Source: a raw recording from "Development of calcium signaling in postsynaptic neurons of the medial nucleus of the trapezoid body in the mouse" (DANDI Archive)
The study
The medial nucleus of the trapezoid body (MNTB) is an auditory brainstem relay of glycinergic neurons, each driven by a giant glutamatergic synapse, the calyx of Held. The authors image calcium in slices from mice aged one day to three weeks, spanning hearing onset (about day 12), while giving receptor agonists or trains of electrical stimuli.

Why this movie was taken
It is one recording of many across ages and stimuli, not chosen for what it shows, and may be uneventful. Slice from a postnatal day 1 mouse, sex unknown; GABA and glycine applied (the session label names only GABA). Times and doses are not stored. Widefield fluorescence of GCaMP, brighter when calcium rises. Left: fluorescence, fixed contrast, not bleaching-corrected. Right: smoothed change from the first 40 s, roughly bleaching-corrected using the last 40 s; black -2.9%, dark grey none, white +8.8%. 199 frames, about 3 s apart, 0 to 594.9 s; pixels binned 2x2. Motion is uncorrected: paired light and dark edges suggest tissue movement, slowly darkening cells may be bleaching, and bands or uniform shifts may be optical. Spatial scale not recorded; orientation may be rotated or mirrored.

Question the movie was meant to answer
Does calcium in MNTB cells at this age change during the recording with GABA and glycine, and if so, in which cells, when and for how long?

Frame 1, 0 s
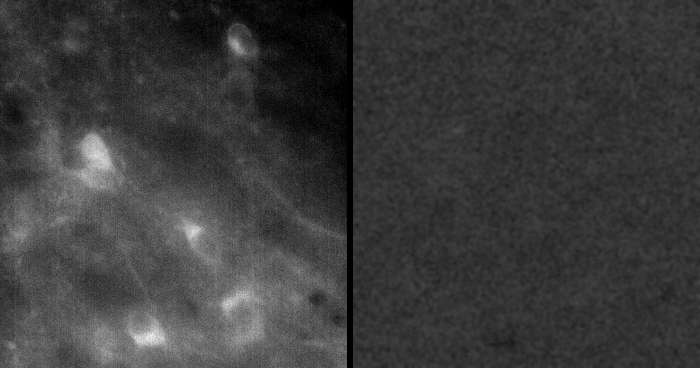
These are neurons of the newborn MNTB, at rest as far as this frame can tell. About five GCaMP-bright cell bodies stand out from a hazy meshwork of dimmer, out-of-focus cells and neurites, and a few thin processes, axons or dendrites, cross between them. Several somata glow as a rim or crescent around a darker centre, as expected when GCaMP is kept out of the nucleus. One large soma is more evenly filled, which could mean more indicator, higher resting calcium or poorer health; brightness alone cannot separate these.

In the mature circuit, each neuron is driven by one calyx of Held and in turn releases glycine. At postnatal day 1 the calyx is only about to form, and inputs are still small and multiple. GABA and glycine open chloride channels. In many immature neurons, NKCC1 keeps internal chloride high while KCC2 is weak, so chloride leaves and the cell depolarizes, which can open voltage-gated calcium channels. The experiment asks whether that happens here; if chloride current only shunts or hyperpolarizes, calcium should stay flat or fall.

The change map is nearly uniform, with no cell departing from baseline, though this frame belongs to the reference period itself.

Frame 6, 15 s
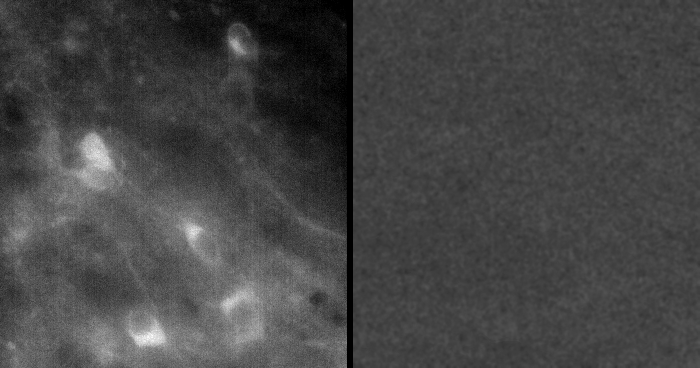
The neurons hold their calcium steady over these 15 s: none of the bright somata, nor the processes between them, separates from its surroundings in the change map. The map lightens very slightly and evenly, over cell bodies, neuropil and dim background alike. A calcium rise in particular neurons would trace their somata, so this is more likely a drift in illumination or an imperfect bleaching correction, although a weak, diffuse neuropil signal cannot be fully excluded.

The quiet is plausible for a slice: in other work, the bursts that reach the auditory brainstem before hearing onset are generated in the cochlea, which a slice has lost. Sampling every 3 s could still miss brief or single-spike calcium signals. There is no sign yet of a GABA or glycine response, probably because the agonists have not arrived, but since their timing is unknown this stretch does not show that the cells are unresponsive.

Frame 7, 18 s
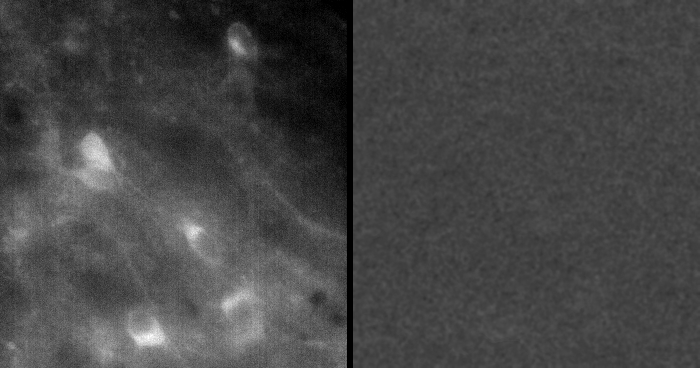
The MNTB neurons remain at a steady calcium level: between 15 and 18 s no soma, rim of cytoplasm or connecting process stands out in the change map, which shows only fine grain that reshuffles from one frame to the next. The faint, even lightening noted earlier has not grown or gathered over the neurons, which weakens the idea of a diffuse neuropil signal and fits small fluctuations in light or correction better.

Resting calcium in these cells is probably being held by the usual balance of small leak and extrusion by pumps and exchangers, with voltage-gated calcium channels mostly closed. The evenly filled soma is as stable as its neighbours, so its brightness does not come with visible calcium fluctuations. Because this is still within the reference period, a constant elevation in any cell would be hidden in its own baseline.

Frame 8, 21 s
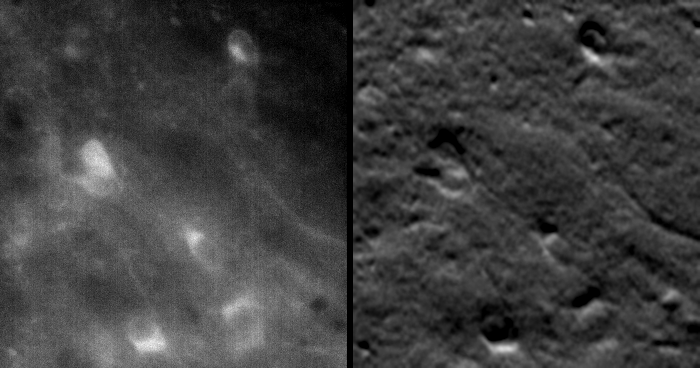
The slice itself moves here, and the neurons show no convincing calcium response. Every bright soma shifts the same way by a fraction of its own diameter within one 3 s interval, leaving a dark edge where it was and a bright edge where it has arrived. Fine processes carry the same paired edges. A calcium rise would instead fill the cytoplasm of individual cells, without matching losses beside them. Some processes fade while another sharpens, so focus probably changed slightly too.

The somata keep their shapes and rims, which argues against swelling or contraction of the cells and for a mechanical push on the whole slice. A disturbance in bath flow, perhaps from solution exchange or agonist delivery, could do this, but nothing here identifies the cause.

Small calcium changes could now be hidden by these edges. A GABA or glycine effect can be judged only once the tissue settles, or by following each soma to its new position.

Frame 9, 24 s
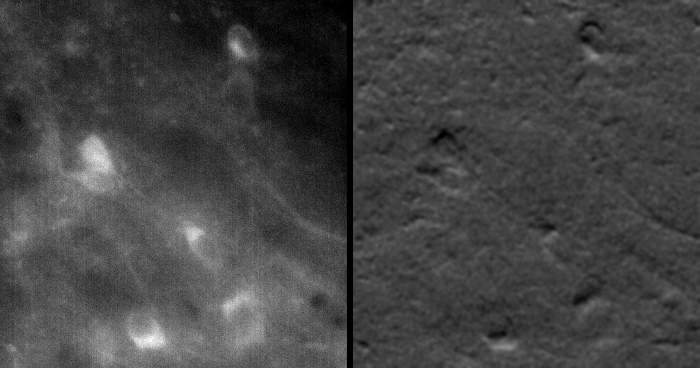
The slice springs most of the way back, and the neurons show no calcium rise beneath the movement. All the bright somata retreat together toward their earlier positions, and their paired edges weaken but keep the same polarity, so a small displacement remains. The long thin process beside the uppermost soma is sharp again, which supports the brief focus change suggested at 21 s.

Such a fast, shared return fits soft tissue recoiling elastically after a transient push. Cell swelling driven by chloride and water entry would probably develop more slowly and change each soma's outline, yet rims and dark nuclear centres look the same as before.

With the edges fainter, the somatic interiors and the neuropil sit close to baseline. This makes a large calcium response hidden by the jolt less likely, including one triggered mechanically, although small changes at the cell margins remain unreadable. Whether the push marked agonist delivery is still unknown.

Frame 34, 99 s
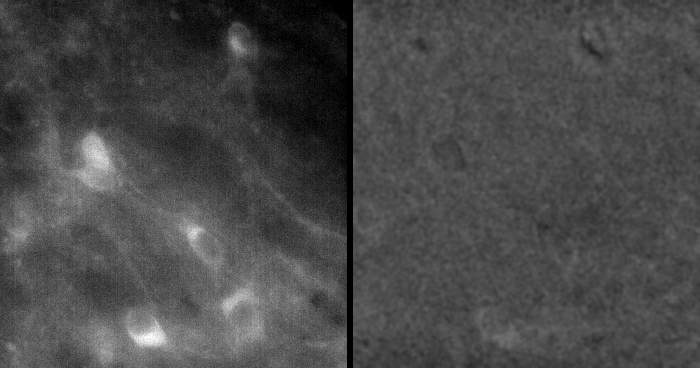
The neurons return to their resting calcium level once the slice settles, then drift slowly apart by small amounts, without a shared response. By 36 s the paired edges are gone, so the tissue recoiled fully and the jolt left no lasting calcium rise. From about 60 s the evenly filled soma gradually darkens, the uppermost soma develops a dark margin with a fainter light edge, and the lowest bright soma, with tissue around it, lightens slightly.

A common GABA or glycine depolarization would probably lift many somata together with a recognisable onset. Instead, the nuclear outline of the middle soma becomes clearer, so slow focus drift probably explains much of this, with uneven bleaching adding to the loss in the brightest cell. A small calcium fall there, or a weak rise in the lowest cell, remains possible; a sharper onset or reversal would support calcium. If agonist has already arrived, it has not opened enough calcium channels to produce a clear somatic rise.

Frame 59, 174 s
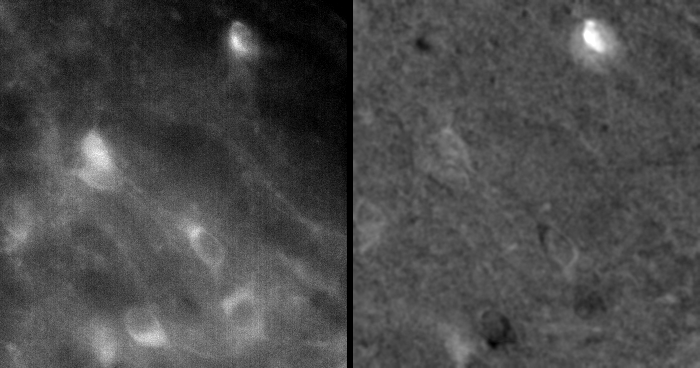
Several neurons change calcium together here, and in opposite directions. A long process and a swelling on it brighten by about 1% from 123 s, then fall back at 135 s. Between 132 and 135 s the uppermost soma begins to rise; by 150-162 s it stands more than three times as far above its surroundings as before, and it stays high at 174 s. In the same 3 s the lowest bright soma starts to darken, losing about a fifth of its excess over the tissue by 147 s, and its ring-shaped neighbour dims slightly. The rise and the fall fill cytoplasm without paired edges or a change in position, so movement does not explain them. From about 150 s the evenly filled soma and a blurred cell beside the lowest soma begin slower rises.

This shared onset fits agonist reaching the slice at about 132-135 s. Chloride leaving the uppermost cell could open its calcium channels, while shunting or hyperpolarization shuts off a resting entry in the lowest. That is a guess: bicarbonate leaving through GABA-A receptors can acidify neurons (PMC3807543), and acid would also dim GCaMP. The middle soma shows only the paired edges of displacement.

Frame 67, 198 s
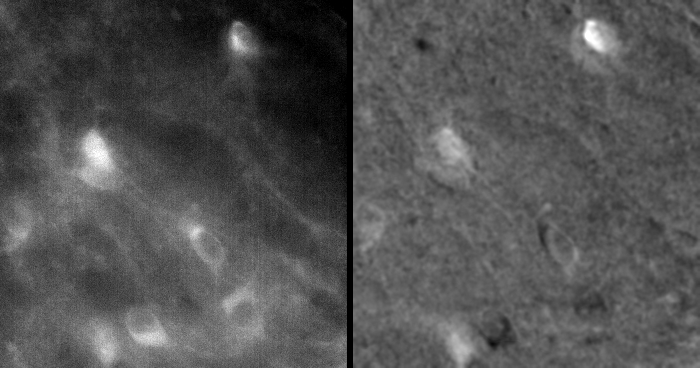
Calcium is now rising in the evenly filled soma and, almost in step, in the blurred cell beside the lowest soma. The evenly filled soma's gain over the surrounding tissue more than doubles between 174 and 198 s and is strongest in its brightest part, much larger than the thin dark margin beside it, so movement alone is a poor explanation. The blurred cell brightens across its body without becoming much sharper, so a real calcium rise is likelier than refocusing. Meanwhile the uppermost neuron is already past its peak and has lost about a quarter of its gain.

Such slow rises suggest sustained calcium entry outpacing extrusion, rather than isolated spikes. Agonist acting on cells at different depths, or with different internal chloride, could produce the spread of onsets and makes one spontaneously active cell a less sufficient explanation.

The middle soma keeps its paired edges without filling, so it shows no clear response. The lowest soma remains darkened with only slight recovery, and its ring-shaped neighbour stays weakly dimmed, so the loss of calcium there is sustained rather than deepening.

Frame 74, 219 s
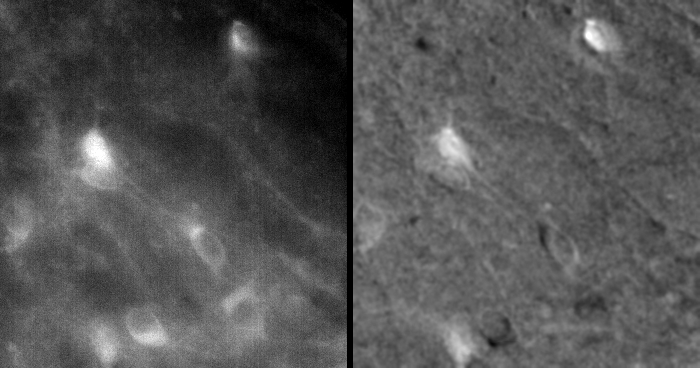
The evenly filled neuron keeps accumulating calcium: its soma gains steadily from 198 to 219 s, with no abrupt step or decay between samples. Entry therefore still seems to exceed extrusion by pumps and exchangers. A short process at its upper pole lightens from about 201 s, and the tapering opposite pole and the thin fibre leading from it toward the middle soma also stand out more. Depolarization may be opening calcium channels in the proximal neurites too, but these outlines also sharpen, so focus drift could be exposing them and adding to the somatic gain.

The uppermost neuron is clearing calcium at the same time: even after allowing for its slow displacement, nearly half of its peak gain is gone by 219 s, and its halo fades with it. Its fall during the second cell's climb shows that the two are not in step. The blurred cell near the bottom holds its gain. The middle soma still shows only paired edges, and the lowest soma stays darkened while recovering slightly.

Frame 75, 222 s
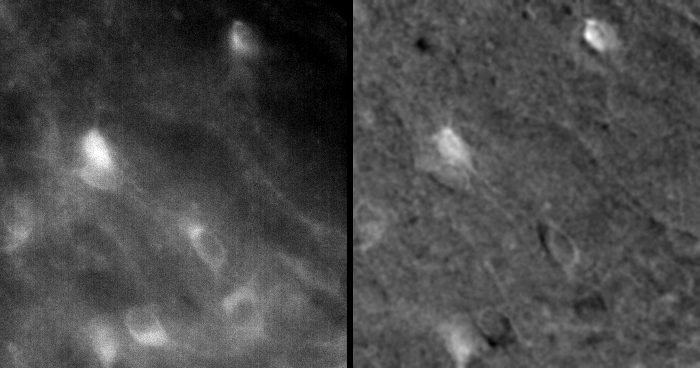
The neurons show no calcium event of their own in this 3 s sample; the whole slice dims at once. Every soma, the neuropil and the cell-free background lose about 0.7% together, while the evenly filled soma keeps its excess over the surrounding tissue. Faster extrusion or weaker calcium entry would act cell by cell and would not darken empty background, so a brief drop in light is the likely cause.

The fibre leading toward the middle soma and the short upper process fade along with everything else. This sample therefore neither supports nor weakens the idea that calcium has spread into the proximal neurites.

Measured against its surroundings, the uppermost neuron only continues its slow decline, the blurred cell near the bottom stays bright, and the lowest soma stays darkened. No other neuron joins. One sample cannot show whether the evenly filled cell has reached its plateau.

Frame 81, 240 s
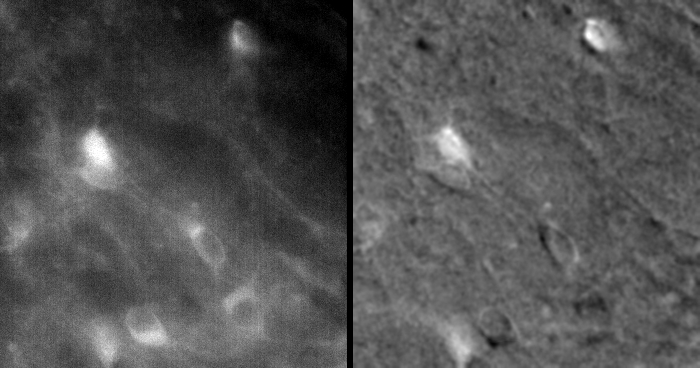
The evenly filled neuron levels off with its calcium high. The whole slice regains its lost light by 225 s, and the soma's excess over the surrounding tissue then stays almost constant to 240 s, about a third above its level before the rise. Calcium entry and extrusion now seem close to balance, which would suit a lasting depolarization or slowed clearance. The movie cannot say which, or whether agonist is still present. The blurred cell holds a similar plateau.

The uppermost neuron is on a different course: its signal keeps falling, and by 240 s it has lost nearly two thirds of its peak gain. What remains looks more rim-like beside a stronger dark margin, because this part of the slice is also slowly shifting.

The lowest soma recovers only slightly and is still well below its level before 132 s, so whatever removed its calcium signal persists. The middle soma keeps only its paired edges, and no further neuron joins.

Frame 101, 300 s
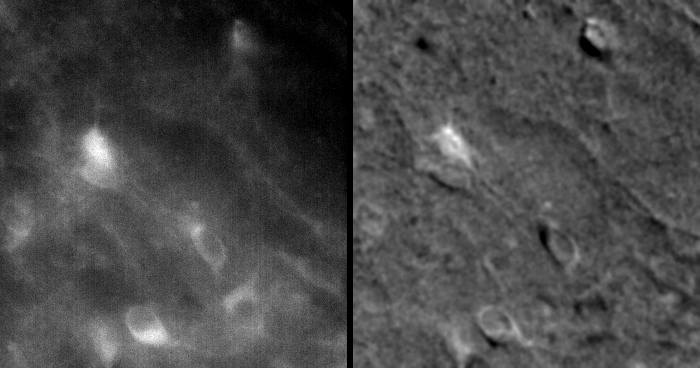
The responses unwind during this minute, most abruptly in the lowest neuron. From about 273 to 288 s its soma brightens back to the level it had before darkening at 132-135 s, ending a loss of about 140 s. The gain fills the cytoplasm, with a weaker rise over the nucleus and no jump in position, so returning calcium entry explains it better than focus. A rapid return after a rapid loss would suit relief from inhibition, perhaps as agonist washes out or receptors desensitize; recovery from acidification is an alternative.

The uppermost neuron, falling since about 170 s, is back near its starting level by 264-270 s, roughly 130 s after its rise. It then drops below that level as its dark margin deepens, so displacement and defocus contribute to the last part. The blurred cell beside the lowest soma loses almost half of its gain, while the evenly filled neuron eases by about a fifth, so clearance differs between cells.

The ring-shaped neighbour stays weakly dimmed, and the middle soma still shows only paired edges, now stronger. A further dimming at 297-300 s affects the whole slice and is optical.

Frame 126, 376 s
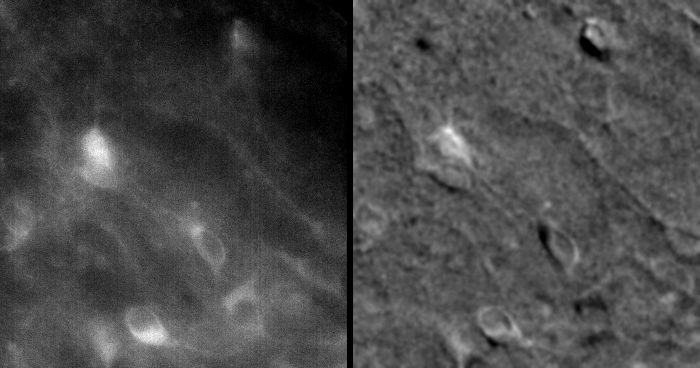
The evenly filled neuron slowly clears calcium, and no new response begins over these 76 s. Its excess over the surrounding tissue falls steadily, with about a quarter of the gain present at 300 s gone by 376 s, yet it is still well above baseline more than three and a half minutes after its rise began. Such slow easing suggests that extrusion only just exceeds a dwindling entry, through lingering depolarization or poor clearance. Focus drift could also hold up part of this signal.

The uppermost neuron no longer stands above its starting level; the partial rim beside its deep dark margin is what displacement and defocus leave behind.

The lowest soma holds the level it regained, which matches the one it had before its loss, so its earlier darkening was reversible rather than bleaching. The blurred cell changes little, and the middle soma keeps its paired edges. Long fibres on the far side of the middle soma carry similar light and dark edges, fitting persistent tissue displacement better than calcium entry into axons or dendrites.

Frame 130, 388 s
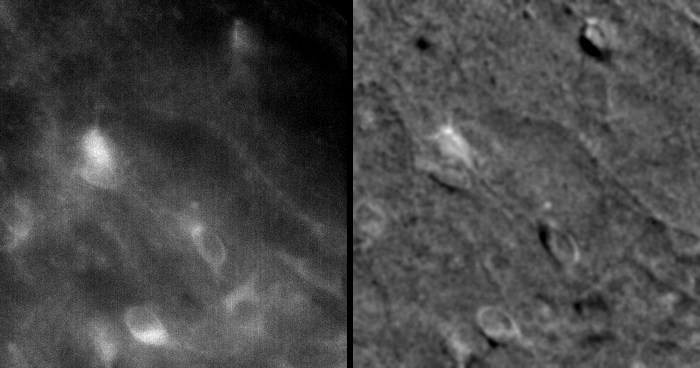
The neurons begin and end no calcium response over these 12 s. The evenly filled soma stays clearly above its baseline, and its slow decline is too gradual to separate from flicker in so short a stretch. GCaMP generally releases calcium within about a second or a few, so a gain lasting minutes is unlikely to be slow indicator decay. If it is calcium, entry must be continuing or clearance must be very slow, though a lasting focus offset could supply part of it.

The uppermost neuron keeps its partial rim beside the dark margin, and the lowest soma its light rim. The middle soma and the long fibres beyond it keep their paired edges almost unchanged, so the tissue is resting in a displaced position rather than still moving. A small spot beside the middle soma also stays lightened, perhaps a process in better focus; it shows no transient that would mark local calcium entry.

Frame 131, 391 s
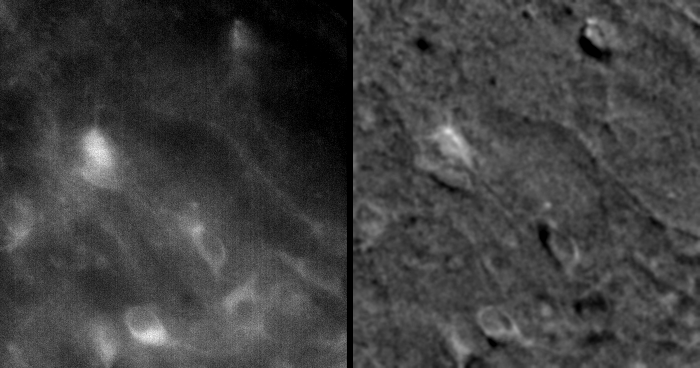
The neurons show no new calcium event in these 3 s. The evenly filled soma keeps its raised signal relative to its surroundings, while the short processes at its upper pole and the rim of the lowest soma dim slightly. The neuropil and cell-free background darken by the same amount, about 0.6%, so a small drop in light is likelier than several cells clearing calcium together. Extrusion by pumps and exchangers would not be expected to lower the signal in cells and surrounding neuropil alike within a single sample.

The middle soma's dark edge deepens with the general dimming and without any filling of the cytoplasm. The spot beside it dims only marginally, and the uppermost neuron's partial rim is unchanged. The evenly filled cell therefore remains the only strong candidate for calcium still elevated, and this sample neither speeds nor interrupts its slow clearance.

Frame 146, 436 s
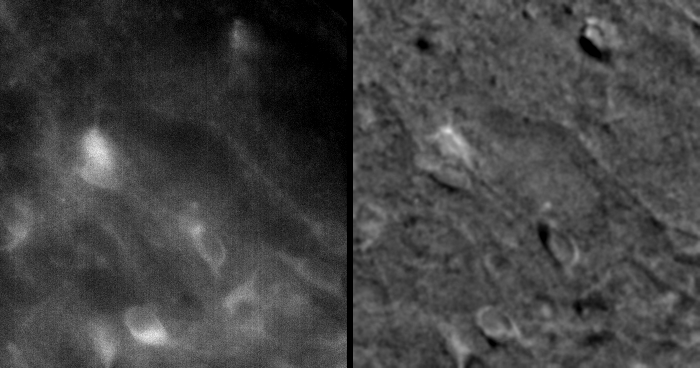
The evenly filled neuron goes on clearing its calcium, very slowly. Between 391 and 436 s it loses about a fifth of its remaining gain over the surrounding tissue, without an abrupt step, and is still above baseline more than four and a half minutes after its rise began. The bright upper pole and its short processes persist while the body of the soma softens, so the remaining signal is increasingly concentrated there. Extrusion slightly exceeding entry would lower the somatic signal, with a fixed focus offset keeping the fine processes visible. The tissue hardly moves in this stretch, so a new displacement is not needed to explain the easing, although slow defocus or bleaching could contribute.

The uppermost neuron, the middle soma and the lowest soma keep their earlier edges and rims without filling. No further neuron responds, so there is no sign of a second, shared GABA or glycine response.

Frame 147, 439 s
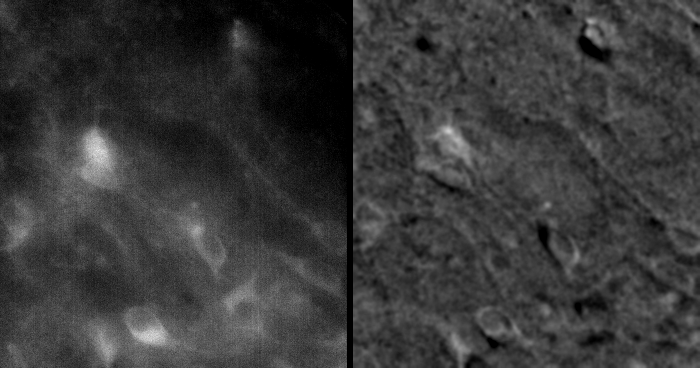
The neurons show no new calcium event in these 3 s. The evenly filled soma loses a little signal, most visibly at its bright upper pole and along the flank facing the middle soma, but the surrounding neuropil and cell-free background darken with it. Calcium extrusion works cell by cell and would not dim the whole slice within one sample, so a small dip in light is the likelier cause, as at 391 s. Measured against its surroundings, the soma keeps most of its gain, so this sample adds little to the slow clearance already under way.

The uppermost neuron's partial rim, the middle soma's paired edges and the lowest soma's outline dim slightly with the background but keep their shape and position. The tissue is therefore not visibly moving again, and no other neuron has joined.

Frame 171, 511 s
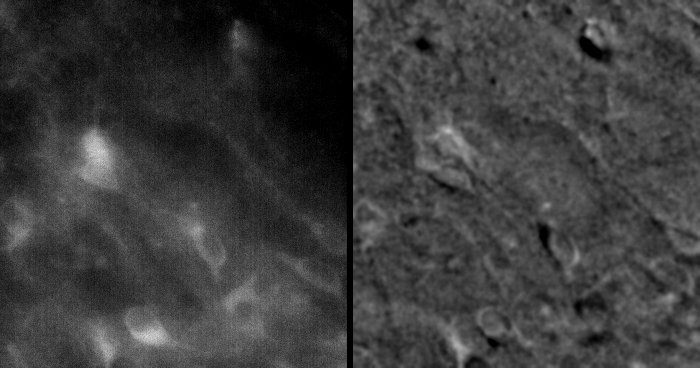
The evenly filled neuron is clearing more of its calcium: measured against the surrounding neuropil, its somatic gain fades gradually from 439 to 511 s, losing about a third, with no single step of its own. This is not the slice-wide dimming seen at 391 and 439 s; it continues the slow recovery in that cell. What remains is a weaker patch near the upper pole and pale outlines along the flanks, so part of this residue is probably a focus or position offset rather than raised calcium. Extrusion slightly outpacing a dwindling entry would give such a slow decline, about six minutes after the rise began, though continued defocus or bleaching could produce some of it.

The uppermost neuron's rim and dark margin and the middle soma's paired edges barely change. The lowest soma loses a little signal, slowly and with some loss of sharpness. Thin processes near its ring-shaped neighbour become a little clearer, consistent with slight focus drift. No other neuron begins a response.

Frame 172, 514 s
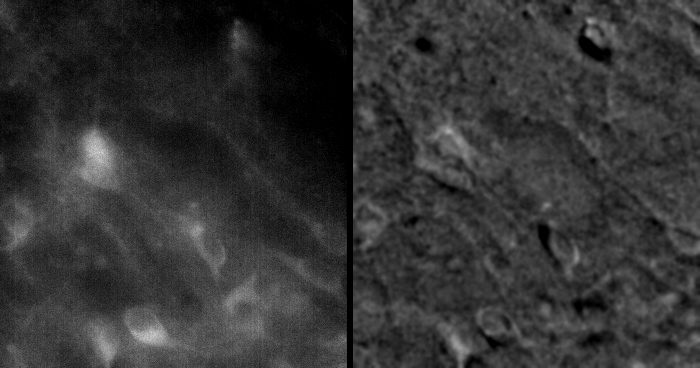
The neurons show no new calcium event in these 3 s. The evenly filled soma dims slightly at its upper pole and along the flank facing the middle soma, but the neuropil and the cell-free background darken by a similar amount, so this is probably another small dip in light or focus, as at 391 and 439 s. Measured against its surroundings, the soma keeps the weak residue it had at 511 s, and this sample neither speeds up nor reverses the slow clearance suggested there.

The residue still lies mainly at the pole and along the flanks, with the same dark margin beneath. Raised calcium throughout the cytoplasm should fill the soma more evenly, so a lasting focus or position offset probably supplies much of what remains. The uppermost neuron's rim, the middle soma's paired edges and the lowest soma's outline stay in place, and no other neuron responds.

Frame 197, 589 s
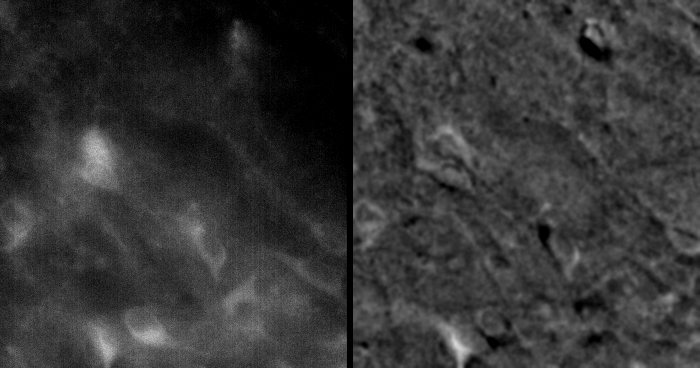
The evenly filled neuron has probably cleared almost all of its calcium by 589 s: its soma keeps losing its gain slowly and ends only a few percent above the excess it had over the tissue before its rise, leaving pale flanks and pole around an interior near baseline. That hollow pattern fits a lasting focus or position offset better than raised calcium throughout the cytoplasm. The bleaching correction relies on these last 40 s, so the exact endpoint is uncertain.

The blurred cell near the bottom brightens gradually, most clearly from about 538 s. This time its core and tapering process gain while the tissue beside them darkens, and its outline sharpens, so slow refocusing is likelier than a second response, although a late calcium rise cannot be excluded. The lowest soma fades slowly and loses sharpness over the same period, which also suits focus drift.

The movie therefore supports rises in the uppermost, the evenly filled and probably the blurred cell, and a reversible fall in the lowest soma. They could reflect GABA or glycine acting through chloride, but the unrecorded application time leaves that unproven. The middle soma shows no convincing response.

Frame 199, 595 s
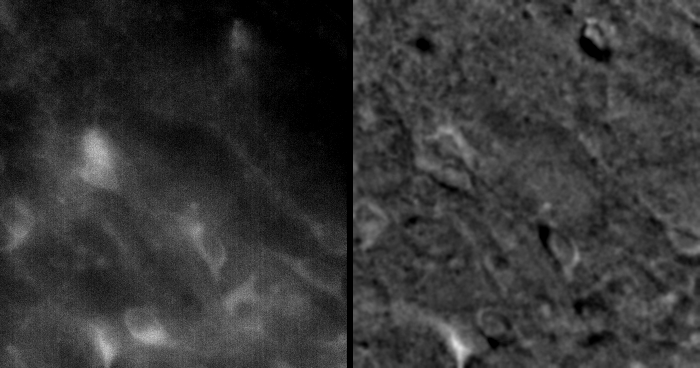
The neurons end the recording without a new calcium event: over these last 6 s, no soma gains or loses signal by more than ordinary frame-to-frame flicker. The evenly filled neuron keeps pale flanks and pole around an interior near baseline. An unchanged rim of this kind supports a lasting position or focus offset, with most of the cell's earlier calcium load probably already extruded.

The middle soma keeps its dark edge and light rim, and its interior stays unfilled. Its small changes between samples are no larger than the noise, so they carry no sign of calcium entry.

The blurred cell near the bottom is the one clear gain still present at the end. It shows no event in these samples, which alone cannot separate a late, sustained calcium rise from the focus drift favoured earlier. Because this stretch also sets the bleaching correction, complete recovery of the evenly filled neuron cannot be confirmed.

